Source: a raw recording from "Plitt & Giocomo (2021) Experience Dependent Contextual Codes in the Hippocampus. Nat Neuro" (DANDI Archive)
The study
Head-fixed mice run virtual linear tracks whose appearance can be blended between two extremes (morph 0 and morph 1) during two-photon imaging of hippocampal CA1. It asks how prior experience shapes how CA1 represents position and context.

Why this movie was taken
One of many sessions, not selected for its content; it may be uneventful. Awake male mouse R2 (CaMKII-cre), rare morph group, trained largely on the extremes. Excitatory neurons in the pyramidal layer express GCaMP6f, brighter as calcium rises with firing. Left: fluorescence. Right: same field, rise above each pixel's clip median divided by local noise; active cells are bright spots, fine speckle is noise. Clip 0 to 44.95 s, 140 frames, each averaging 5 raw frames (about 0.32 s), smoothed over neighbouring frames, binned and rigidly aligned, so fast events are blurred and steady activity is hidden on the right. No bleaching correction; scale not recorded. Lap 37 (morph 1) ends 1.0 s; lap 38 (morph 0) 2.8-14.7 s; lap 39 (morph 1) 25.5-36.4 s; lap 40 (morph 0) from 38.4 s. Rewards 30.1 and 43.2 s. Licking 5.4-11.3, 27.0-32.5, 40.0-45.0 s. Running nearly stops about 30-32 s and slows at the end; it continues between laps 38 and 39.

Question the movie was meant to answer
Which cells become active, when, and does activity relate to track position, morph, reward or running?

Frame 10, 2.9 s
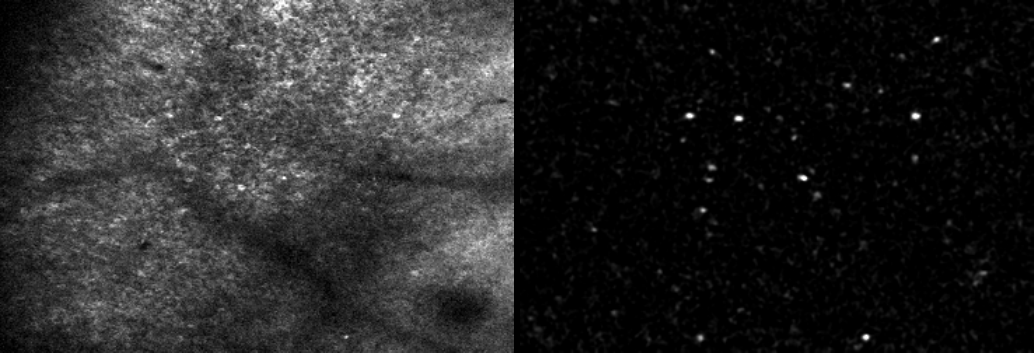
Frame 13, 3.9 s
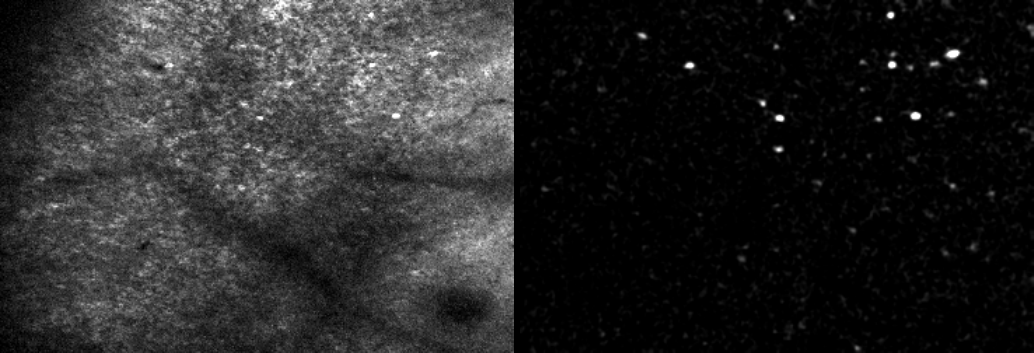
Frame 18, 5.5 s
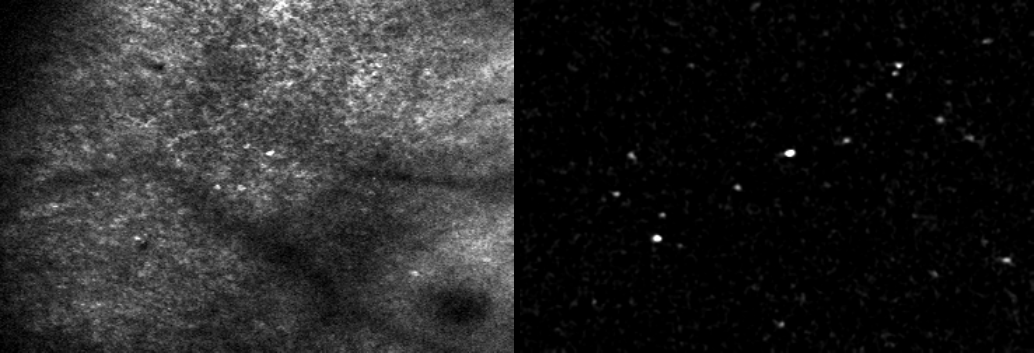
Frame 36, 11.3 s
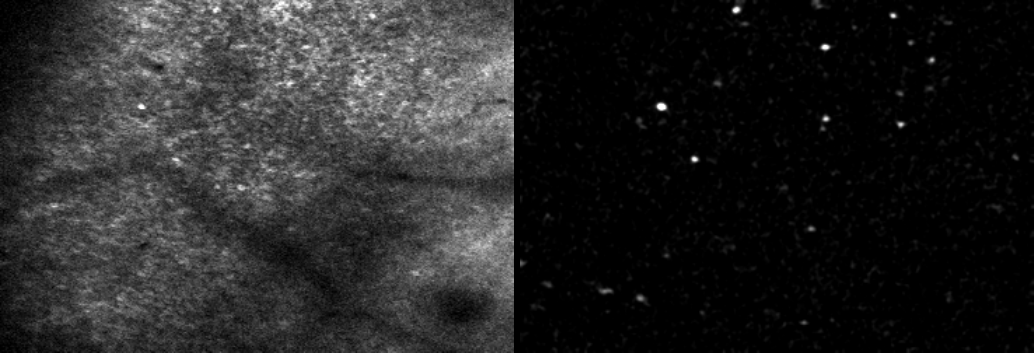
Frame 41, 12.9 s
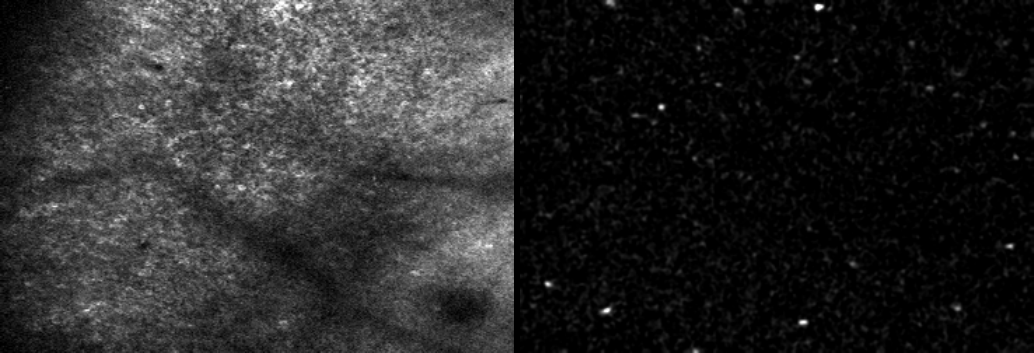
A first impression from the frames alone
An apparent morph 0 start cell instead tracks time or distance since the previous lap ended. Frames: by position in the close-ups, the same cell is bright at 2.9 s, 16.5 s and 38.5 s. These times are about 1.9, 1.8 and 2.1 s after laps 37, 38 and 39 ended. Two of them coincide with entry to a morph 0 lap, but at 16.5 s no lap starts for another 9 s. The cell is not evident at 25.5 s, when lap 39 begins 10.8 s after the previous end. The other two start cells are not evident at 16.5 s. Inference: the short gaps make a delay-locked gap cell look like a morph 0 start cell, so part of the early-track match between laps 38 and 40 may be gap coding that spills past the lap boundary. Distance run in the gap or the gap's scene could replace elapsed time.

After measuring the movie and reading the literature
A hippocampal "start" cell follows the last lap's end
In one 45-second recording, a mouse hippocampal cell that looked like a marker for the start of one virtual track fired about two seconds after each of three laps ended, including once when the next lap was still nine seconds away, and up to nine other cells repeated with it.

The single-cell observation holds: 3 of 3 events of cell A follow a lap end by about 1.8-2.0 s. What drives A could not be tested, and only one long gap exists in six movies.

Cell A is one compact spot at the same pixels each time. Two events coincide with morph 0 entry. The third comes 9 s before the next lap, which is morph 1, and A is silent when that lap begins. A morph 0 start field cannot give that pattern.

A is not alone. Its neighbour B fires in the same 3 of 3 gaps. In all, 10 of 296 sites repeat after every lap end, against a shuffled maximum of 4 in 1000 runs and at most 1 when the middle gap is realigned. The count falls to 6 and 4 at stricter thresholds, still above matched nulls. Population activity in the long gap is unlike the short gaps at lap end, resembles them (0.4-0.6) at about 1.2-1.9 s and then parts from them. C and D respond at 2 of 2 morph 0 entries and not in the long gap, so gap spill-over explains A, not the whole early-track match.

Could processing have made this? Each frame averages five raw frames and is smoothed over neighbours, which can shift an onset by about a frame. That weakens the pre-entry onset on lap 38 but cannot create an event 9 s early. Baseline division exaggerates rare events, but A is equally clear in the raw panel. Stated shifts are at most 1.5 px, and brightness barely differs between gaps and laps (74.8 vs 73.9). Excerpting matters most: 45 s with one long gap cannot show reliability, and in that gap length, preceding morph and missing reward are confounded.

Elsewhere the support is mixed. Short-gap cell sharing beats its null in 3 of 5 other movies (458, 530, 254) and not in 527 or 320; in 458 the timing is inconsistent. In 458, the same field, none of the ten cells fires. Short gaps also cannot separate lap end from the next lap start.

Time and distance fit equally (0.18 vs 0.17 mean shift), and a fixed gap scene would fit too. The source paper could not be opened. The nearest opened paper, from the same laboratory, analyses activity in such gaps relative to reward and track ends (PMC12229899). What is left as new is a clear example, in one clip, of a lap-end-tied cell that can pass for a context-selective start cell. Whole-session traces would settle it.

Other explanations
1. Morph 0 start cell: contradicted by 1 of A's 3 events (16.2-17.5 s). Under 0.05 for A; still the simplest reading for C and D (2 of 2 morph 0 entries, 0 of 1 morph 1 entry).
2. Chance extra event at 16.5 s: possible for one cell, poor for ten (null max 4/1000). About 0.05.
3. Response to the gap's visual scene or a hidden gap position: fully compatible and untested. A sister-lab task uses a black curtain then a grey zone; this session's scene could not be read. About 0.4.
4. Distance rather than time: unresolved. A's response is longer in the long gap (5 frames vs 3-4), where mean speed falls to 28 cm/s, a weak lean to distance only.
5. Running speed: A is silent through other fast running at 18-28 and 33-37 s. About 0.03.
6. Reward or omission: lap 38 was unrewarded and lap 39 rewarded; A fires after both. Under 0.05 for A. For the early, gap-specific cells, reward outcome and preceding morph are confounded.
7. Artefact or processing: see full report. Under 0.05; two perfectly superposed cells cannot be formally excluded.

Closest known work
Nearest: PMC12229899 (Sosa, Plitt & Giocomo 2025; opened, passages read). Same: CA1 two-photon, same laboratory, laps separated by a variable grey "teleport" period, longer after omitted rewards or no lick; it analyses activity in that period and says reward-relative sequences extend sparsely into it. Differs: its anchors are reward and track coordinates; here cells repeat relative to lap end after one unrewarded morph 0 lap, one rewarded morph 1 lap and one morph 1 lap of unseen outcome. Left as new: the demonstration, in one cell plus up to nine others, that an apparent morph start cell repeats in a long gap; the passages read do not show this.
PMC10712950 (opened, passages read): rat hippocampal time vs distance cells on a treadmill, which varies speed as this clip does not.
PMC12712063 (opened, passages read): mouse CA1 time/distance encoding in cue-constant grey running, starting at run onset; here the trigger would be a track's end.

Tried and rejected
Tests that failed or went against the reading:
- Time vs distance: no discrimination.
- Same field in session 458 (registration 0.53 vs 0.07 flipped; local patches 0.57-0.93): 0 of 10 gap cells fire; of the track cells C is weak at other times and D is silent. The detector finds 300 sites there, five active in all three gaps. Turnover or a small plane change could explain it.
- 458's five shared sites have inconsistent latencies (e.g. 2.11, 0.63, 0.73 s). Latency r for its pairs is -0.02 (8 sites, unlike morphs), 0.90 (7, unlike) and 0.50 (12, like). At thresholds 100-130 its opposite-morph pairs no longer exceed the pair-null maximum.
- 527: opposite-morph gaps share 2 and 3 sites, within null maxima 3 and 4, although population correlation rises to 0.22-0.29.
- 320: gap 1 stays near zero with both others, including one that also follows a morph 0.75 lap.
- 254: gaps follow like laps (0.5, 0.75), already match at 0.57 at lap end and do not converge.
- My earlier "4 of 5 movies" is withdrawn: it used no null.
- Lap 39 start vs laps 38/40: correlation at most 0.08, so not a generic start or run state.

